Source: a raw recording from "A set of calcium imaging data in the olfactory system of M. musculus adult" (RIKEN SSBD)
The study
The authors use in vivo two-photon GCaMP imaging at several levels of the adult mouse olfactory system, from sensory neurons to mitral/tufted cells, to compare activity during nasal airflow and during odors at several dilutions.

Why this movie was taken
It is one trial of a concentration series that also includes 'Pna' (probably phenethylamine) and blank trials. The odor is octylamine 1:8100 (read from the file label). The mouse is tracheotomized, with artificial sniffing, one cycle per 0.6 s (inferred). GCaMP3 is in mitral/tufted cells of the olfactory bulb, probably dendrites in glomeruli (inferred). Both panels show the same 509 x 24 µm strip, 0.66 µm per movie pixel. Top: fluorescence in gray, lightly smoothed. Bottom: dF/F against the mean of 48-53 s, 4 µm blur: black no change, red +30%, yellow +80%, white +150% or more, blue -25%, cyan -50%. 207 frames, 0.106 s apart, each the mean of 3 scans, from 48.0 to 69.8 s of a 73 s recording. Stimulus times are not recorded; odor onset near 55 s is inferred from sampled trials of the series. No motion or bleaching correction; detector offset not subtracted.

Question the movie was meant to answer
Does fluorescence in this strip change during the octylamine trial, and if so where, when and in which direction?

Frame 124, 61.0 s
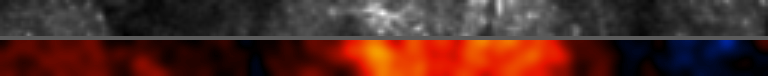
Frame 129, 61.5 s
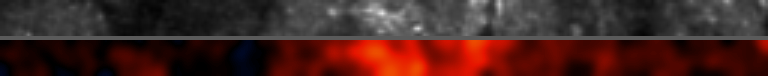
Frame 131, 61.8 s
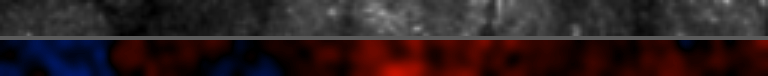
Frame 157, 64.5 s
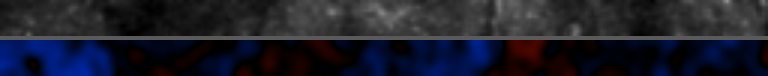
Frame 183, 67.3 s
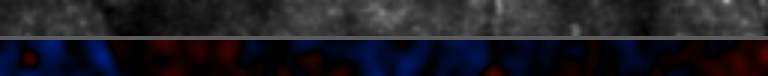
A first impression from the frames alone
The post-odor deficit follows earlier airflow drive, not the size of the odor response. Seen: after about 62 s the near end (odor peak about +58%) sits 7 to 11% below rest and the second block (about +100%) 5 to 8% below. The third block had the largest rise (about +130%) but stays within about 4% of rest. From the notes, the two depressed territories pulsed with airflow before the odor and the third did not. Inference: the undershoot is probably lost airflow-evoked (tonic) input rather than a calcium-dependent after-effect, indicator saturation or activity-dependent bleaching, any of which should be worst in the third block. This would make resting fluorescence partly a readout of sniff drive, which odor can remove for seconds.

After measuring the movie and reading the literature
After odor, some airflow-driven glomeruli lose their rhythm
In both octylamine trials examined, from one mouse, two patches of olfactory bulb that had pulsed with each artificial sniff fell below rest and pulsed much less for seconds after the odor, while a strongly odor-driven neighbour that hardly pulsed returned close to rest.

What is missing comes first: sensory axons were not imaged in these trials and the airflow was never stopped without odor, so the cause is untested. All evidence is one strip in one mouse, with two octylamine trials.

The observation holds. After octylamine 1:8100 the near end and second block sit 9.4 and 6.6% below rest on the colour scale, the third block +0.7%, although the third block rose most during odor. The same order appears at 1:2700 and not in the blank.

The addition is that airflow-locked pulsing falls too. In equal windows the near end keeps 0.14 and 0.17 of its amplitude and the second block 0.35 and 0.41; residual pulsing remains above the noise floor. The right end, airflow-driven with little odor response, keeps 0.81 and 1.13 in the same trials, so sniffing continued. At the second/third border pulsing and deficit decline together over roughly 20 µm while the odor rise continues, though at 1:2700 a -9% deficit reaches the edge of the third block.

How general is it? Where both airflow pulsing (over 6%) and odor rise (over 30%) are strong, 4 of 5 block-trials show it; with a 4% limit, 4 of 11. The dim gap and mid territories are the exceptions. Where odor rise was at most 30%, pulsing survived in 11 of 11, though two fell about 10% in level. Where airflow pulsing was slight, 0 of 4 fell early by more than 3.4%, but b1 fell later to -3.1 and -6.8. So the title is too simple: airflow drive alone explains none of the blank-subtracted variance, odor size 23%, their product 37%.

Pulse and level recover together at the near end (rho 0.83, 0.71). In the second block they do not: pulsing partly returns, level stays low. Weakened airflow drive is therefore likely at the near end (about 70%) and only even odds in the second block. Postsynaptic inhibition with a floor remains a serious rival: a block with nothing to lose cannot show a deficit, so the flat third block does not exclude a calcium-dependent after-effect. Averaging of three scans cannot create the loss; a small axial shift cannot be fully excluded.

The nearest paper opened, PMC8059884, links M/T suppression to reduced glutamate drive; PMC4585128 shows lasting habituation and cross-habituation. Against a peripheral origin of rest, nerve block in rat left respiration-locked firing intact (PMC3166066). What remains as new is the joint fall of airflow pulsing and resting level after odor in two territories. The source paper could not be read and may already plot it.

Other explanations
1. Postsynaptic after-inhibition or after-hyperpolarization with a floor: all blocks may be inhibited, but only those with tonic calcium can fall. Explains low mean, pulse loss and the flat third block; b1 falling late (-3.1, -6.8) fits. Against: b1 shows early sniff-locked after-activity (5.9, 5.7%), so any inhibition is not uniform. About 35%; not separable here.
2. Activity-dependent bleaching or saturation. For: second block stays low to the end. Against: near end recovers, pulsing is lost more than the mean, third block with the largest rise stays near rest. As a contribution to the second-block mean about 10%; as the whole effect under 5%.
3. Focus or tissue shift: image correlation fell to 0.956 and 0.975 (1:8100) and 0.954 and 0.930 (1:2700) after odor, which activity changes could also cause; an axial shift cannot be excluded, but would not readily spare pulsing at the right end and repeat by territory. About 5%.
4. Stopped or weakened sniff: right end keeps ratio 0.81 and 1.13 in the same trials. Under 3%.
5. Airflow amplitude alone sets the deficit: rejected as general rule; blank-subtracted R2 0.00 across odor trials. Odor size alone: R2 0.23.

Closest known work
Nearest: PMC8059884 (opened, passages). M/T calcium suppression often co-occurs with glutamate falling below baseline, read as reduced excitatory drive, with sensory adaptation as one possible cause. Same: below-rest calcium as lost drive. Differs: not tied to airflow pulsing after odor.
PMC4585128 (opened, passages): glomerular responses fall for minutes after a 30-s odor, with cross-habituation between similar odors. Differs: tests odor pulses, not airflow pulsing or resting level.
PMC5719977 (opened, passages): M/T adaptation to background odor, early part ascribed mostly to sensory neurons.
PMC3166066 (opened, passages): blocking the olfactory nerve in rat left spontaneous firing and its respiration locking unchanged; against a mainly peripheral source of rest.
PMC3610170 and PMC8369031 (opened, passages): no post-odor airflow loss found there.
PMC7378796 (not opened; abstract opening): respiration locking of sensory and projection neurons.
Left as new: the joint loss of airflow pulsing and resting level after odor, in 2 territories and 2 trials.

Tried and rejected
Decoded the colour scale; registered the strip; excluded puncta, deficit stays -20.5%. Equal-window amplitudes with an off-frequency floor replaced the first short windows, which had made the loss look nearly total (0.4%). Across columns, deficit against pulse loss gave rho 0.90 and 0.91 for octylamine, but 0.71 in the blank and 0.69 in Pna 1:2700; blank-subtracted 0.75, 0.85, but -0.08 and 0.26 in the Pna trials. Columns are not independent, so these are descriptive. Blank subtraction uses one blank. Trial 26 could not be opened. The 0.106 s frames (means of 3 scans) still sample each 0.6 s cycle 5-6 times; averaging lowers amplitudes equally at all times and cannot create the loss. The excerpt ends at 69.8 s, so second-block recovery is cut off. The 48-53 s reference sets zero, but all trials share it and the blank shows no such fall in these blocks.

